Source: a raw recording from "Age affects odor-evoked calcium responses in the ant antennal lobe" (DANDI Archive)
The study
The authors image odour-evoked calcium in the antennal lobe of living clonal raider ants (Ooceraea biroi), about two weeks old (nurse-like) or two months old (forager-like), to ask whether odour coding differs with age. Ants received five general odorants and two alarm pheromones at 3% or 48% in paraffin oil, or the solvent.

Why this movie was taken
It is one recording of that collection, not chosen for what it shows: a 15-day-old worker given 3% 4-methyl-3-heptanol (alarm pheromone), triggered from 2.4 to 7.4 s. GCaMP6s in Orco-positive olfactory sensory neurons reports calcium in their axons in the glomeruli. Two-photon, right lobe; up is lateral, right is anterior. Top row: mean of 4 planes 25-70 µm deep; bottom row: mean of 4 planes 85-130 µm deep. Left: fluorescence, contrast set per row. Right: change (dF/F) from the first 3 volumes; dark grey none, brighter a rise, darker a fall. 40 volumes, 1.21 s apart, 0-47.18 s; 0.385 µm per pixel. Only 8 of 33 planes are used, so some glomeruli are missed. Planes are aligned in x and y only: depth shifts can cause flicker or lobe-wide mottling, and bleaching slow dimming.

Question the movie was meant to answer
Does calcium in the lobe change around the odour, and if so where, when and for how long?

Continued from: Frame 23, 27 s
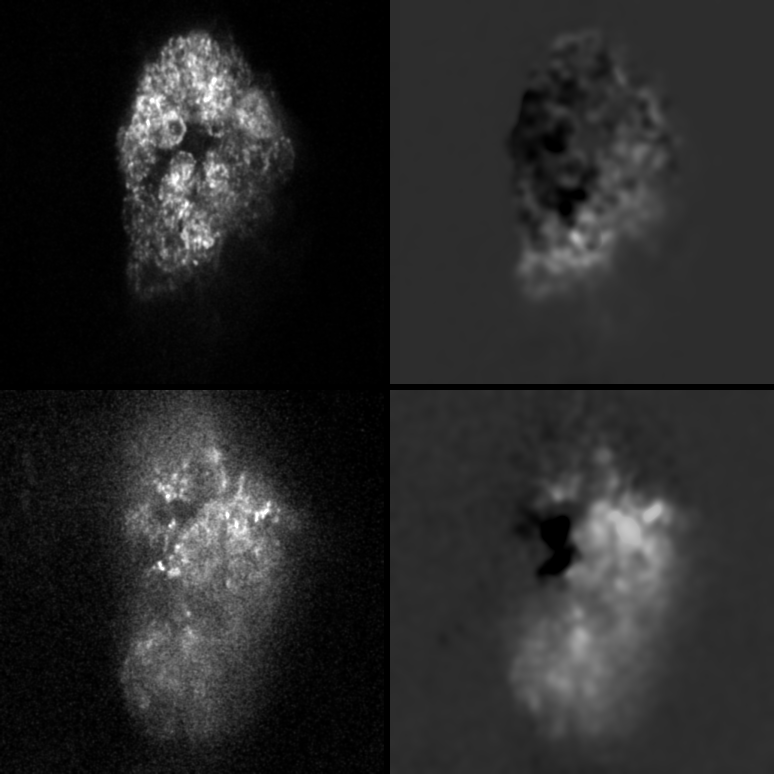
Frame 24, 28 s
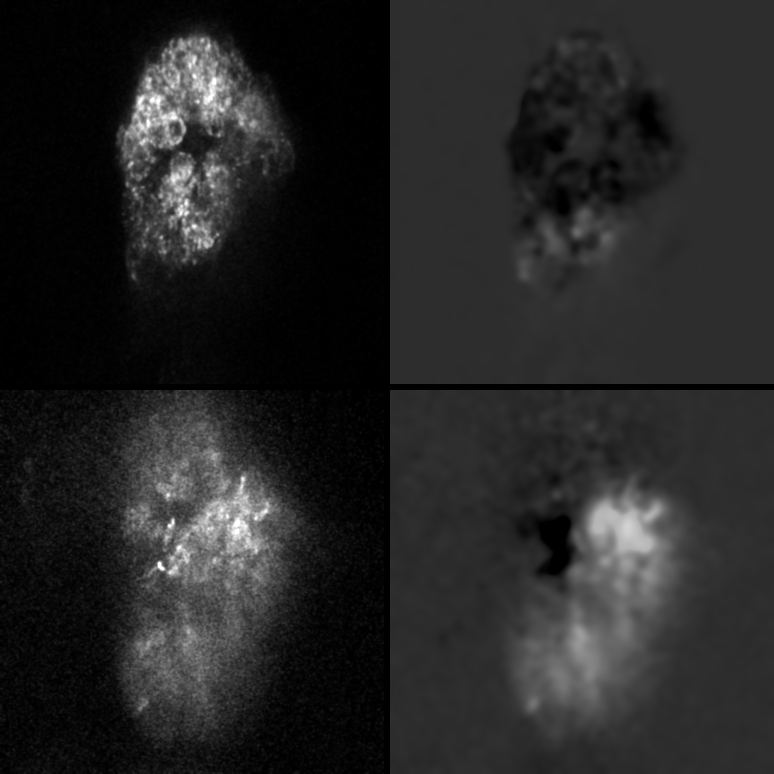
The anterior lobe has probably sunk again, 21 s after the odour ended, so the shallow anteromedial rise at 27 s was displaced tissue more than terminal calcium. Within one volume the shallow anterior glomeruli drop well below baseline and the medial tip of the lobe fades from view, leaving only a few raised medial patches. Falling calcium could dim terminals, but it would hardly shorten the lobe's visible outline.

The deep anterior rise strengthens in the same volume, as at 22 s, and branched strands come into focus there while the deep lateral glomeruli lose their rise. Deep anterior surges have now come at about 12, 17, 19, 22, 25 and 28 s. They are two to five seconds apart and not always opposed by the shallow layer, so irregular body or gut movement fits better than a steady rhythm, and spontaneous axonal activity can't be excluded. A small elongated spot at the deep medial tip brightens again, as it did at 16-19 and 25 s. Its coming and going with the surrounding lobe fits tissue crossing the planes.

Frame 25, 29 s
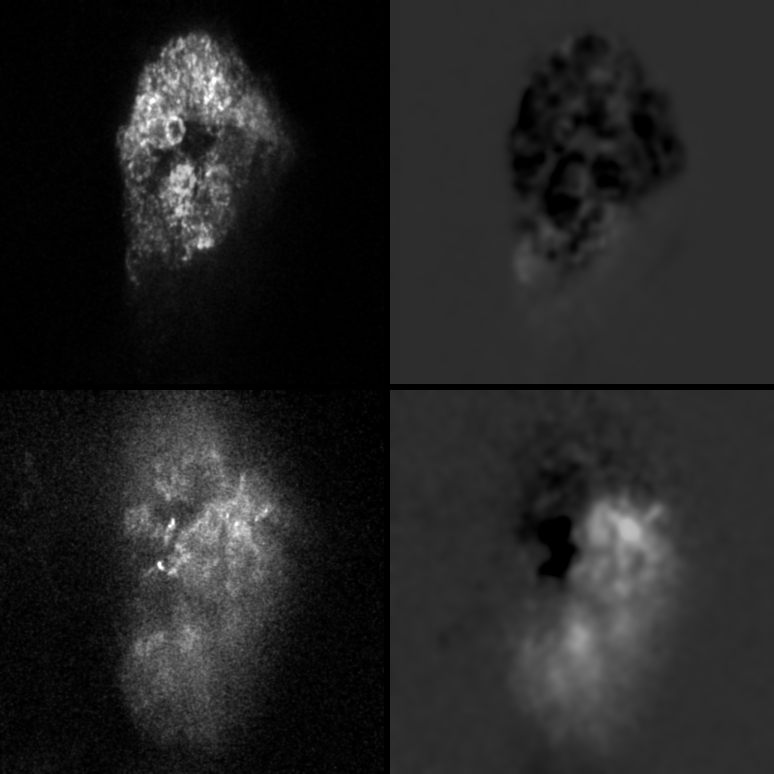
The lobe probably keeps moving rather than swinging back, about 22 s after the odour ended, because both depths lose signal together. The deep anterior rise weakens and its branched strands soften, yet the shallow anterior glomeruli don't recover as they did at 23 s. Instead they stay 20-35% below baseline, and the fall spreads across the shallow lobe into the medial glomeruli, leaving a rise mainly at the posterior-medial tip. The large rimmed glomerulus narrows slightly as its neighbours dim, as if the planes now cut it nearer its edge. A drop in terminal calcium could dim these glomeruli, but wouldn't narrow that cross-section.

In the deep lobe, the elongated spot at the medial tip loses nearly half its brightness within one volume, so it gives no evidence of sustained activity. A compact central-medial rise stands out in roughly the region of the 22 s oval. Spontaneous terminal activity is possible, but recurring displacement remains likelier.

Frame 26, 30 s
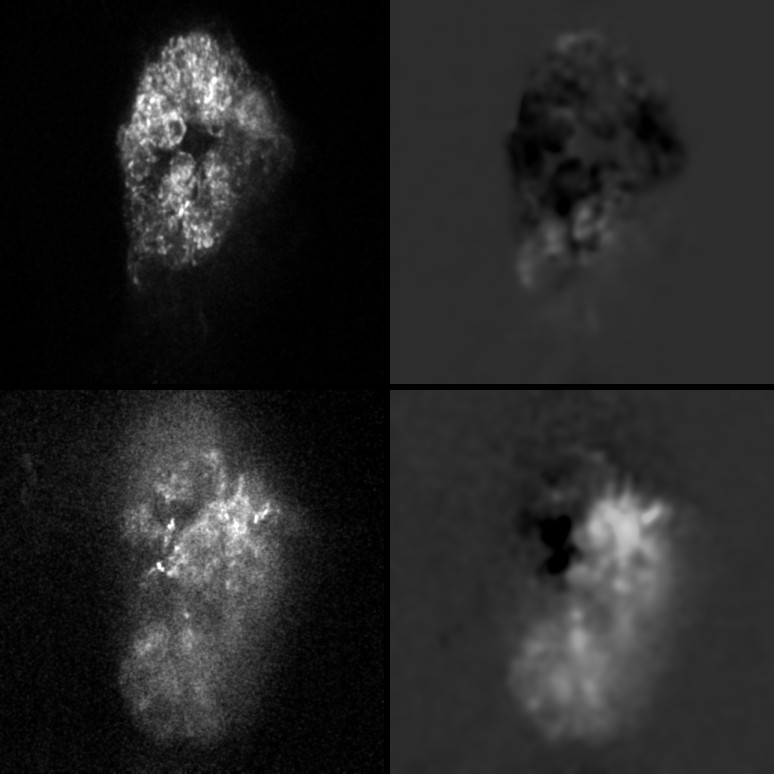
The lobe has probably swung back and steadied, about 23 s after the odour ended, because both depths regain signal and fine structure together. The shallow rimmed glomerulus regains its earlier width beside its returning neighbours, and the medial glomeruli rise above baseline while the anterior and posterior margins stay low. The dimming at 29 s was therefore more likely a brief excursion, perhaps with blur from motion during the scan, than continued movement in one direction.

The deep anterior rise surges as thin spikes and a short rod at the anterior edge sharpen. Calcium could brighten axons already in view, but a faint strand also reappears outside the shallow lobe, medially, where terminal activity wouldn't explain it. The deep central-medial rise persists but splits into two spots as the medial lobe's border sharpens. The small spot at the medial tip also partly returns, so displacement remains likelier than sustained activity.

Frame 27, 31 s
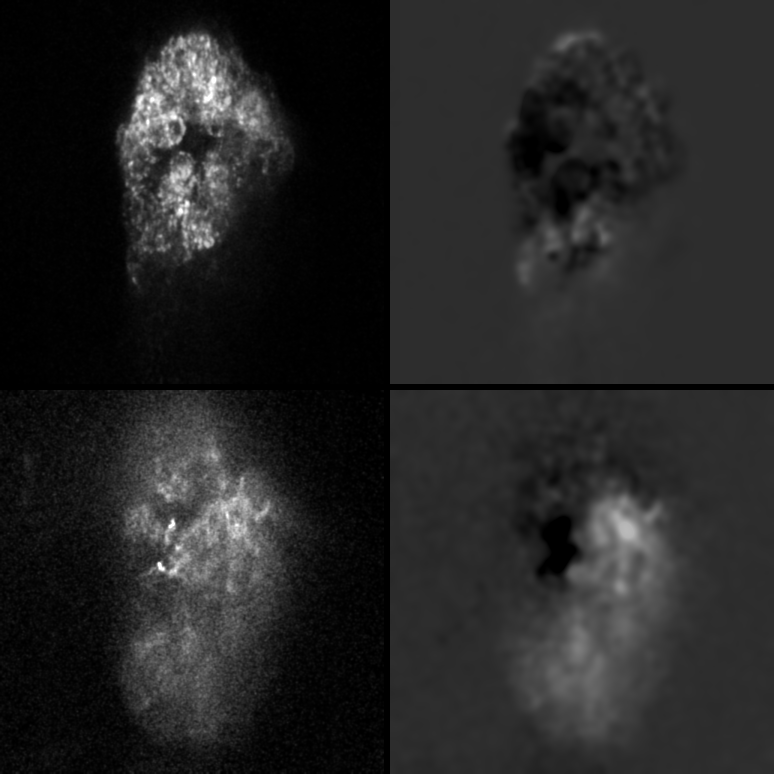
The anterior lobe probably rises back toward its earlier depth, about 24 s after the odour ended, so the steadying suggested at 30 s did not last. The shallow anterior glomeruli recover from a steep fall to near baseline and regain rounded outlines at the tip. In the same volume the deep anterior rise shrinks to a small core with thin branches, and its rod and spikes fade. This is the same reciprocal exchange as at 23 s. Declining calcium could dim the deep axons, but it wouldn't restore the shallow glomeruli or remove the faint strand outside the shallow lobe.

The large rimmed glomerulus and the shallow medial rises change little, so the lobe probably tilts around a steadier centre rather than moving as one block. The two deep central-medial spots weaken into one blurred streak as the surrounding medial rise and border soften, which again favours displacement over sustained terminal activity.

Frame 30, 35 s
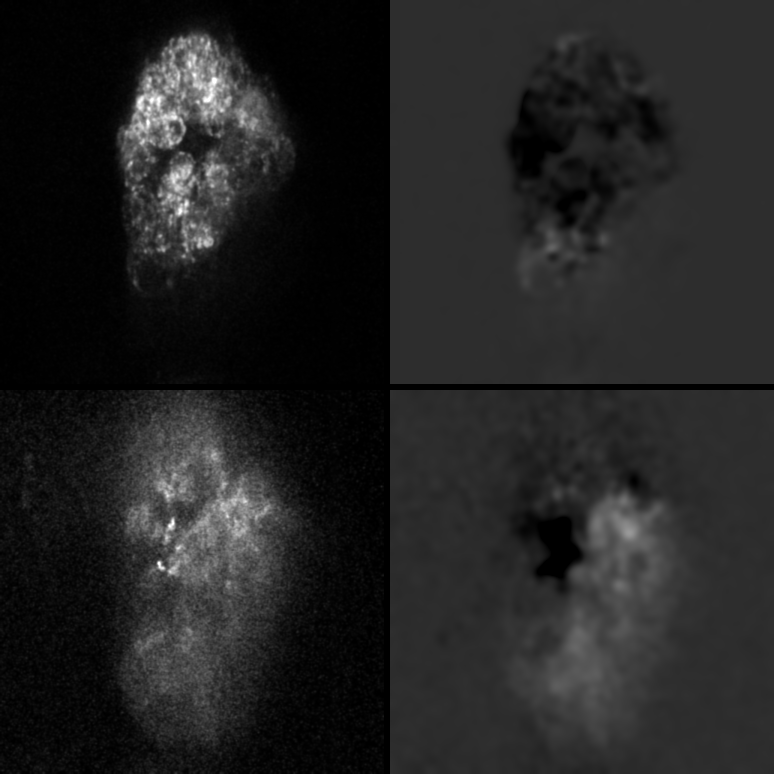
The anterior lobe probably sinks once more and rebounds, 26-28 s after the odour ended, while the slow deep rise continues to fade. The deep anterior rise eases slightly at 33 s, surges at 34 s as its patches merge into a thick arch, then drops by 35 s to about half its 34 s level, weaker than at 31 s. The shallow anterior glomeruli do the opposite, falling steeply at 34 s and partly recovering at 35 s with rounded outlines back at the tip. Faint strands medial to the shallow lobe, outside the glomeruli, show at 34 s and are gone at 35 s, which terminal calcium wouldn't explain.

The rebound also brings back a rimmed glomerulus at the shallow medial tip, like the one at 23 s after a similar surge, so the tissue probably revisits the same position. The deep medial rise has come down to about 50% from 150% at 22 s, and the shallow medial patches weaken with it. Declining terminal activity could contribute to that slow fall, but the intense deep strands remain far below baseline, so the lobe hasn't fully returned.

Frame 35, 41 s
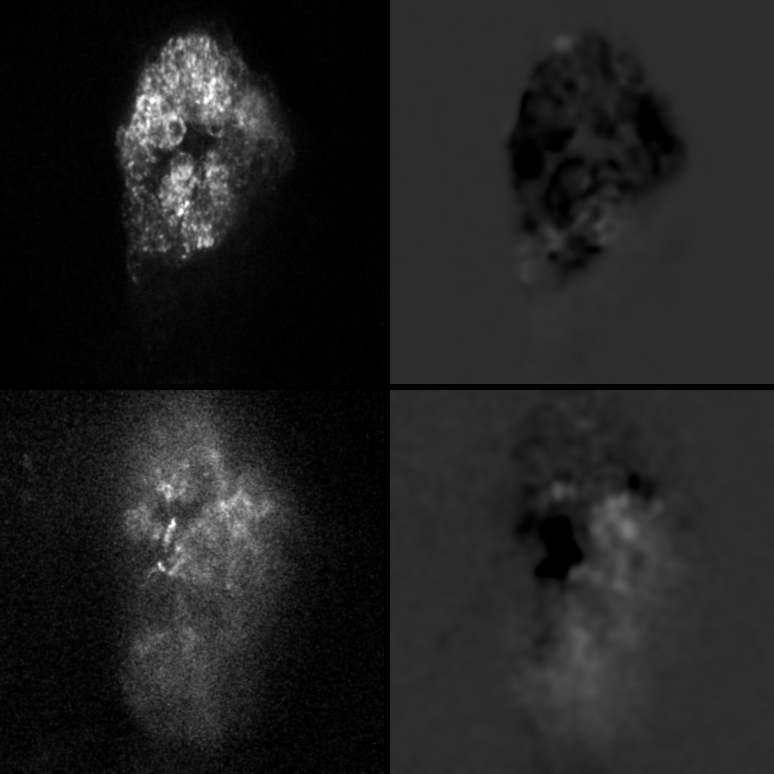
The deep lobe is changing less from volume to volume than before, 28-34 s after the odour ended, with no sign of a new calcium response. The shallow anterior glomeruli settle about 25-30% below baseline, the rimmed glomerulus at the medial tip fades, and a faint curved strand appears briefly outside the lobe at 36 s. The deep anterior rise holds at about 45% at 36-39 s, then eases to about 30% by 41 s, while the deep medial rise declines from about 50% to 35%.

Slow loss of terminal calcium could produce that easing, and so could tissue creeping back toward its starting depth. The intense deep strands don't support a full return: the lateral one holds about a quarter below baseline and the cluster beside it stays at roughly half, its lowest so far. The deep anterior border and strands remain in place as they dim, so a genuine fall in brightness is harder to exclude here than during the earlier jumps. Because the shallow glomeruli stay low while the deep rise shrinks, the layers no longer trade signal. Lasting tilt, perhaps with some bleaching, would explain this better than inhibition of the terminals so long after the odour.

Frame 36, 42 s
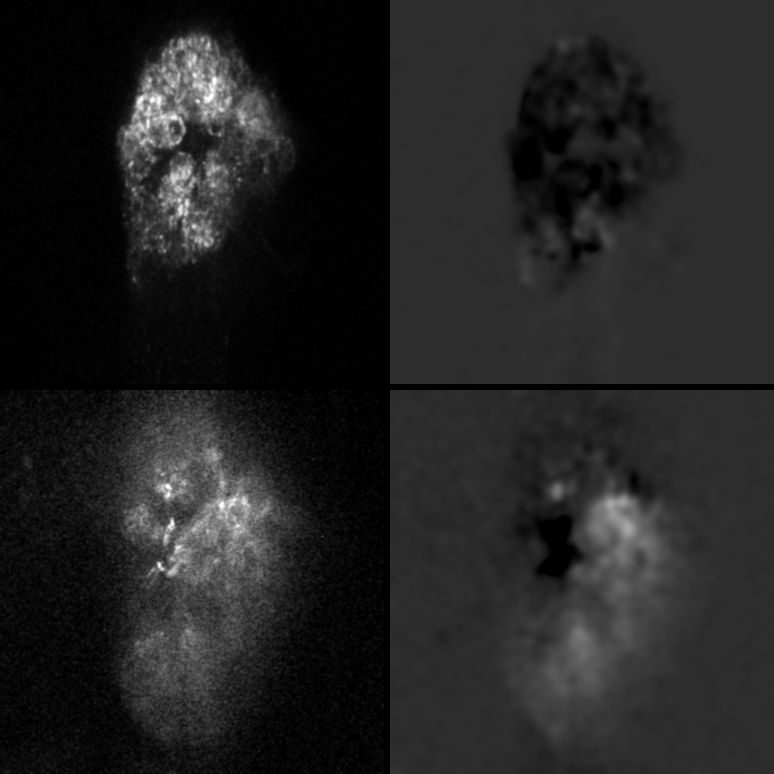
The lobe has probably shifted again, about 35 s after the odour ended, so the quiet decline up to 41 s is interrupted. Within one volume the deep anterior rise roughly doubles and rounds out, and the medial rise grows too. The shallow anterior glomeruli recover part of a steep fall, to about 17% below baseline, and regain rounded outlines at the tip. Because both depths gain signal anteriorly, simple sinking doesn't fit; tilt or uneven stretching fits better, as does sharper focus after motion during the scan.

Calcium entering many terminals could also raise both layers. But the oblique border along the deep anterior lobe, in view since about 12 s, sharpens along with them, and faint strands reappear medially outside the shallow lobe, which calcium wouldn't produce. The shallow central-medial glomeruli fall further in the same volume, which also argues against a lobe-wide calcium rise, though local spontaneous activity within the deep anterior terminals remains possible.

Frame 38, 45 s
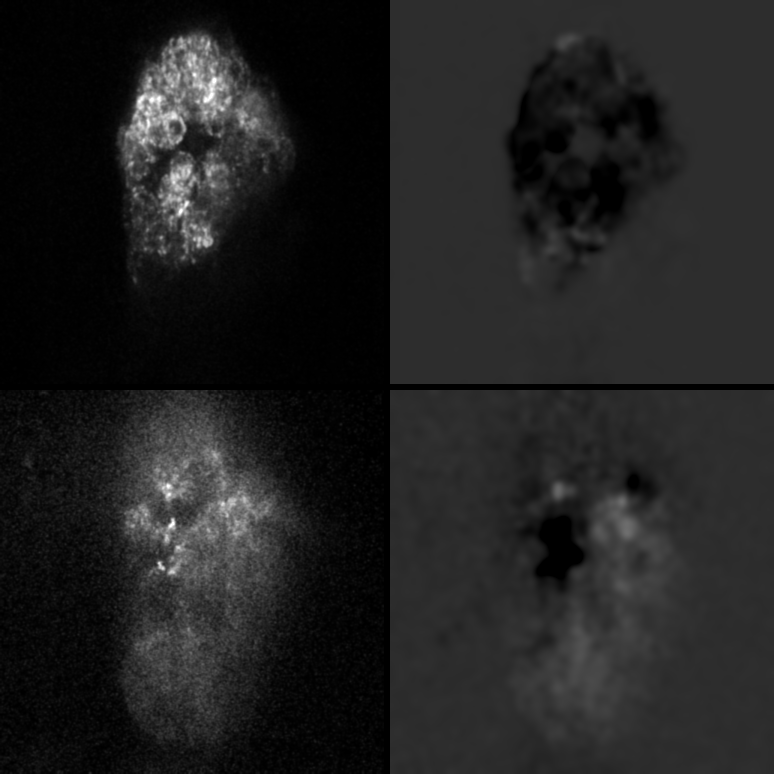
The lobe has probably shifted again, about 37 s after the odour ended, so the deep anterior surge at 42 s was brief and not the start of sustained calcium entry. By 44 s that rise weakens and breaks into short strands, and the oblique border beside it softens but stays in place. Deep lateral glomeruli and an anterior-edge strand stand out more in the same volume, then weaken by 45 s. GCaMP6s decay could dim the deep terminals, but wouldn't remove the faint strands outside the shallow lobe, which have left view.

The two layers don't change together: the shallow anterior glomeruli recover to near baseline at 44 s and drop well below it at 45 s, as the deep rise eases further. The deep lateral glomeruli rise and fall with the shallow anterior ones, as they did at 19 s. This fits uneven tilt or deformation better than inhibition. The intense central strands remain far below baseline and most shallow glomeruli stay low, so the tissue hasn't returned to its starting position, and bleaching may contribute.

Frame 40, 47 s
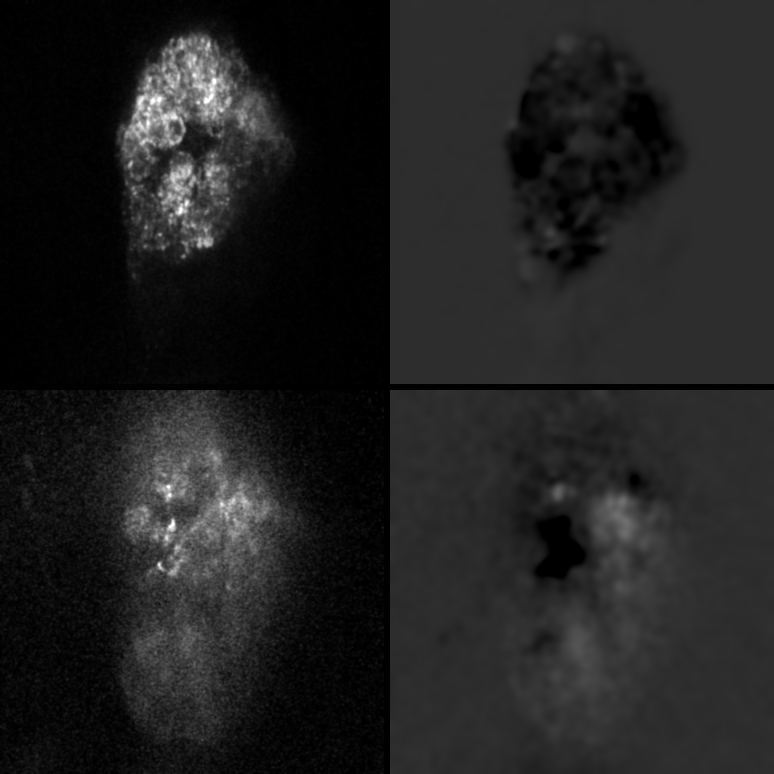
The anterior lobe probably sinks slightly once more, about 40 s after the odour ended, so the movie ends without a calcium response that can be separated from movement. The deep anterior rise eases a little at 46 s and strengthens slightly by 47 s, to about 30% in its core. In that last volume the shallow anterior glomeruli fall further and the small raised patches at the medial tip mostly return to baseline or below. Terminal calcium could change in opposite directions in different glomeruli, but opposed changes in separate layers have accompanied shifts in anatomy before. The shallow central-medial glomeruli recover partly meanwhile, so the tissue is probably tilting or deforming rather than moving as one block.

Across the recording, no single glomerulus rises with the odour and then decays in place. Instead the deep anterior lobe, the deep medial lobe and the shallow medial tip share one slow rise that begins at about 8 s, just after the trigger ended, peaks at about 17-25 s and has shrunk to a quarter or less of its peak by now. Such breadth and slowness fit a gradual displacement and partial return, though slow calcium could contribute. A weak or brief response to 3% 4-methyl-3-heptanol could also be hidden by movement or lie in unsampled planes, so this trial is inconclusive rather than evidence that the terminals stayed silent.

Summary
In the ant's antennal lobe, sensory axons carry receptor responses into glomeruli, where odour identity becomes a pattern of active terminals. GCaMP6s reports calcium in those axons. The brain is already moving before the odour: strands outside the lobe at 0 s have gone by 1 s, and the anteromedial glomeruli fluctuate by about 20%. At 4 s, signal rises and falls at both depths, but the anteromedial rise is no larger than at 0 s and lasts one volume.

The main event is a slow rise. From about 8 s the deep anterior lobe, the deep medial lobe and the shallow medial tip brighten together, to about double or more at 17-25 s, then fade to roughly 15-30% above baseline (deep) or nearly to baseline (shallow tip) by 47 s. Jumps of one volume ride on it, including at 12, 22, 30 and 34 s. Sometimes the shallow anterior glomeruli change the opposite way, as at 23 and 31 s, but across the movie they move with the deep rise as often as against it, so tilt or deformation fits better than simple sinking. The intense central strands and most shallow glomeruli stay low, so the lobe has not returned to its starting position.

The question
Fluorescence changes after the odour, but this movie does not show clearly that calcium does. During 2.4-7.4 s no glomerulus gives a rise that can be separated from movement. The large change is in the deep anterior and medial lobe and the shallow medial tip. It starts about a second after the trigger ended, peaks 10-17 s after it and takes over 20 s to fade. In another ant, Camponotus fellah, projection-neuron calcium usually peaks within about a second of odour onset or soon after its end and recovers within seconds (PMC2841603), though those are different cells. A second recording of the same odour in this ant has only a deep rise of about 20% averaged over the lobe, peaking near 15 s, and two other ants show about 10% or less. Displacement is therefore likelier, but slow calcium is not excluded, because terminals dim at rest would also come into view if their calcium rose. The question is not answered: weak or brief activity could be hidden by movement or lie in unsampled planes.

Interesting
1. The lobe moves before, during and after the odour, so the movement is not in itself an alarm reaction. Whether the slow shift from 8 s has anything to do with the odour or with the airflow changing as the trigger ends is unknown. Filming the body during pheromone, solvent and no-air trials, with a calcium-independent label in the lobe, would separate these.

2. Intense deep central strands dim from about 8 s. One holds a quarter to a third below baseline, and the cluster beside it falls to about half. They could be an axon bundle, trachea or other autofluorescent tissue leaving the planes, with bleaching adding to it. Displacement is likely, identity uncertain. Emission spectra, unlabelled ants and a dense depth stack would identify them.

3. Some shallow glomeruli have bright rims and dimmer cores, and the largest keeps its ring throughout. Sensory axons may end mainly in the outer shell, as they do in honeybee glomeruli (PMC4148592), leaving the core to other neurons. Moderate confidence, because the planes are averaged and movement changes the cross-sections. Co-staining sensory axons, projection neurons and synapses in fixed lobes would test it.

